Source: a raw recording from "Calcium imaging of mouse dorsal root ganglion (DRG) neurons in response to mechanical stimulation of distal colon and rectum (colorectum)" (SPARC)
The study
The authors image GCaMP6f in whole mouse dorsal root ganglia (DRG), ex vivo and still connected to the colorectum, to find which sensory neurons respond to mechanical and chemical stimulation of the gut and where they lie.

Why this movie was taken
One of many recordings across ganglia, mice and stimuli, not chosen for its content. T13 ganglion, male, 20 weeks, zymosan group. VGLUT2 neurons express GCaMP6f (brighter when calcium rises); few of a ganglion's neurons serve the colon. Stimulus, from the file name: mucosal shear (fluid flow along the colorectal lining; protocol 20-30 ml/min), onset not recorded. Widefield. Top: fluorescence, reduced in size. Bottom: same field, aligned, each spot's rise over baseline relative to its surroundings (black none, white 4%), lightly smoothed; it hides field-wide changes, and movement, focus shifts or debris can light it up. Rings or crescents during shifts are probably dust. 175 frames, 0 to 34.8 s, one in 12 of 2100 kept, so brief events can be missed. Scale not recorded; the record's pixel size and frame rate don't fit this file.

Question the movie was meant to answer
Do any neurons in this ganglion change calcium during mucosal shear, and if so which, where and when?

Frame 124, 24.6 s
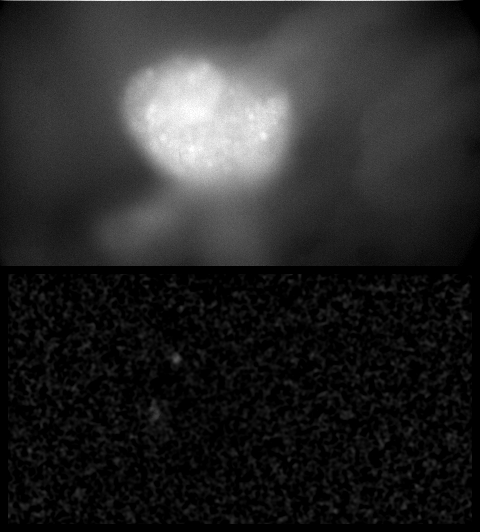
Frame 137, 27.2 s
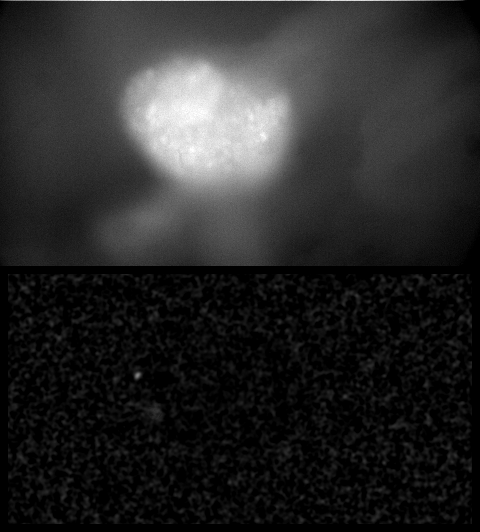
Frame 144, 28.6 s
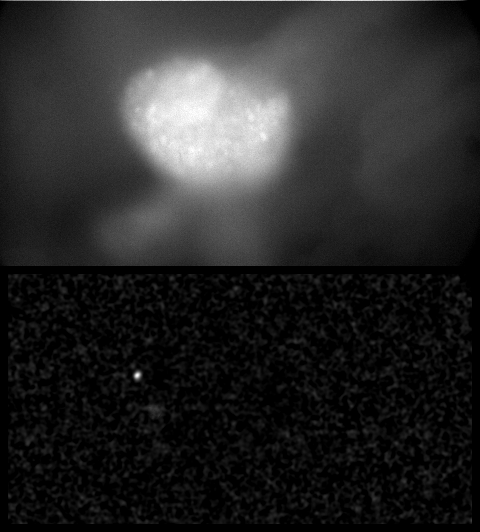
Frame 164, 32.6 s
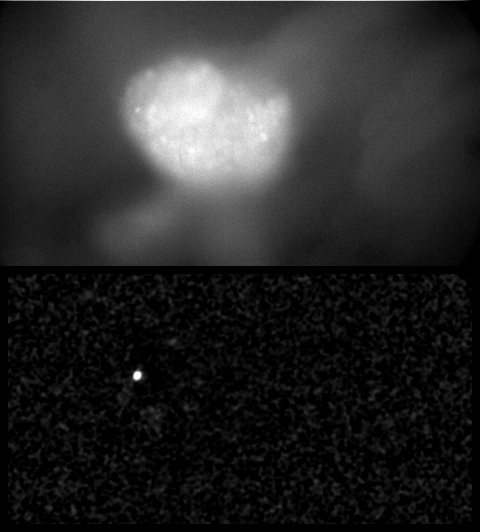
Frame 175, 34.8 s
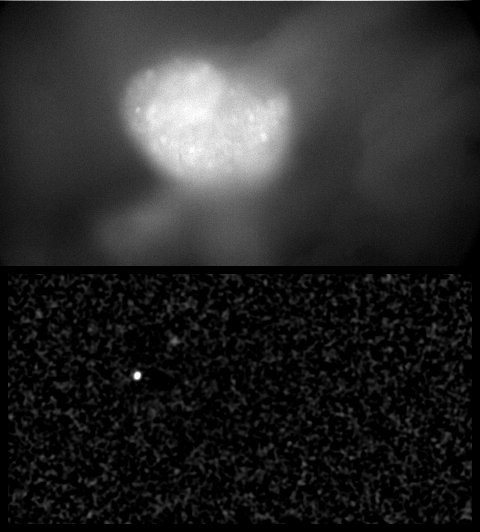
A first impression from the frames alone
A neuron silent during probable flow starts firing about 0.6 s before the second field jump and stays loaded to the end. Seen: no clear signal at this site until a small blip near 26.0 s, a rise from 26.6 s, the whole-field jump at 27.2 s, and saturation of the map from about 28.6 s. The notes' unprocessed measurement reaches about 18% above its surroundings near 33.4-33.8 s and is falling at 34.8 s. Established: spikes invading a soma raise GCaMP6f. Inference: if 27.2 s marks flow stopping, most of the discharge follows flow, so this could be an off-response, a late after-discharge, or a response to flow already slowing before the tissue moves. Rebound of the colon wall or muscle when flow ends could also drive it, and spontaneous firing remains open. It is the largest event here and does not look like a simple shear-on response.

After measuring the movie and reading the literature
Late-firing sensory neuron near probable flow end
In a mouse sensory ganglion, one nerve cell stayed quiet for about 26 seconds of a gut-flow recording, then began firing just before the tissue jumped (probably flow stopping) and kept firing; whether the flow or its ending caused this could not be tested.

What cannot be settled comes first. No second shear movie exists at this focus, nor a flow log or stimulus-free recording, so the cause of this discharge is untested.

What is seen is solid, in one cell of one movie. A soma-sized spot at the ganglion's left edge shows no calcium rise for over 25 s, a marginal blip at 25.8-26.0 s, a rise from 26.6 s, and steps near 26.8, 28.6 and 30.6 s to about 15% above its surroundings, falling slowly at the end [6,15,28]. It is visible in unprocessed frames [7]. The rise is significant before the tissue jump at 27.2 s (z 8.1), but only 16% of the peak is reached by then [33]. Movement did not make it: 406 control sites never exceed 1.3% late, and focus is stable [15]. Nor did averaging or projection: the trace uses single frames. One frame in 12 was kept, so brief earlier spikes could be missed. The staircase looks like summed GCaMP6f transients from low-rate spiking, which this laboratory describes [12,24].

The field jumps only at 5.2 and 27.2 s, at the same frames in the second shear movie [8]; with program-controlled valves [5,9] I infer flow on and off. The onset then falls inside flow, so an offset trigger cannot explain it. A boost of the later, larger steps by offset remains possible.

The other movies help less than they first seemed to. The cell is silent in Lyr2_3-S and Lyr2_2, but another cell that is active in both Lyr1 movies also vanishes in both Lyr2 movies [33]; the focus probably differs, so this is no test. In Lyr1_2, at the same layer, the cell does not respond to distension (maximum 0.7%) [33]. That would fit a mucosal afferent [29], or a cell that does not serve the colon.

In Lyr2_3-S a different cell starts at 26.0-26.2 s [15,28]. So the strongest event in each of two shear movies begins just before the same jump: 0.5-2% by chance, but 22% if any of four active sites per movie had counted [33]. No tissue movement is seen at 26 s that could have triggered them [33]. Against stimulus locking, one cell fires at 2.8 s, before probable flow [28], and another fires at varied times in three movies [33].

The nearest paper, PMC7991386, uses the same preparation and reports sparse shear spikes; I found no late or offset firing in the parts read [9,12]. Spontaneous DRG calcium activity in inflammation is known [25]. I rate this a real discharge, most simply spontaneous or ongoing (about 0.4), with late shear firing and response to flow slowing each near 0.2-0.25. Repeated flow steps of different lengths at one focus, with a flow log, would decide.

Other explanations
1) Late or unreliable shear-driven firing during flow that then outlasts it: about 0.25. For: onset lies inside probable flow, no response to distension at the same layer [33]. Against: about 21 s latency after probable flow onset. 2) Response to flow slowing, pressure change or wall movement just before the visible jump: about 0.22. For: a different cell starts at 26.0-26.2 s in Lyr2_3-S [15,28]. Against: no displacement step at 25.8 or 26.2 s in either movie (all <=0.020 px, background SD 0.027 and 0.038 [33]); no flow log. Muscle rebound belongs here; Guo 2019 lists nifedipine in its bath, which would damp contraction (not verified for this recording). 3) Off-response triggered by the 27.2 s event: about 0.08 for the whole discharge. The rise is significant before the jump (z 8.1), and so is Lyr2's (z 12.6, 39% of its peak [33]). However 84% of the main cell's peak comes after the jump, so an offset boost of the later steps is not excluded. 4) Movement, focus or dust: <0.02 [15]. 5) The rest, about 0.03: for example direct mechanical or local ganglion effects. Separate caveat: Lyr1 and Lyr2 shear files might be two focal planes of one trial (about 0.1). Against: shared fixed pattern outside the ganglion (0.92, shifted at most 0.36) and different approach after the 5.2 s jump [23], uncorrelated intensity jitter (0.12) [11]. If so, the two late cells would come from one trial, not two.

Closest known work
Nearest: PMC7991386 (opened in parts): same preparation and stimulus, shear transients usually <2 Hz, baseline rise above 0.5 Hz, which matches the staircase; left as new is only the late, offset-straddling timing in one cell, cause untested. PMC6513768 (opened in parts; Guo 2019): same lab, lumbosacral DRG, flow likened to fine mucosal stroking; >3% per spike, recovery 1-2 s; no offset analysis in the part read. PMC6288476 (passages opened): mucosal afferents silent at rest, brief burst to stroking, insensitive to distension; silence to distension fits, the late sustained discharge does not. PMC11017743 (passages opened): spontaneous calcium transients in L4 DRG in inflammatory pain, stopped by lidocaine; cutaneous, in vivo, GCaMP6s. PMC3791392 (passages opened): maintained stretch gives maintained firing of colon endings; offset not examined in what I read. PMC12140901 (search abstract only): clustered firing after nerve injury.

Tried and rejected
Clipping (max 221), focus change, registration residue, shared step across control sites: rejected [6,15]. Projection, averaging or excerpting: the trace comes from single kept frames of the upper panel with no time averaging, so neither the map's smoothing nor a projection made it; one-in-12 sampling limits onset to 0.2 s, merges spikes and can hide brief earlier ones, so 'silent' means no calcium rise seen at 5 frames/s. My earlier argument that silence in Lyr2_3-S speaks against reliability is withdrawn: y141,x180 is active in both Lyr1 movies (5.6%, 6.4%) and in neither Lyr2 movie (max 0.8%, 1.0%), so Lyr1 cells can be invisible in Lyr2 [33]. Also withdrawn: y92,x176 as a repeatable shear response. It rises at 9.0 and 10.2 s in the shear movies, but is bright at 0.4 s in Lyr2_3-S, again at 24.4 s in the main movie, and rises at 19.4 s in Lyr2_2, so ongoing activity fits better [33]. Other mice: 20200618 T13 shows only slow decays; 20200414 L5 shows many sites stepping together with distension; neither has shear [23].

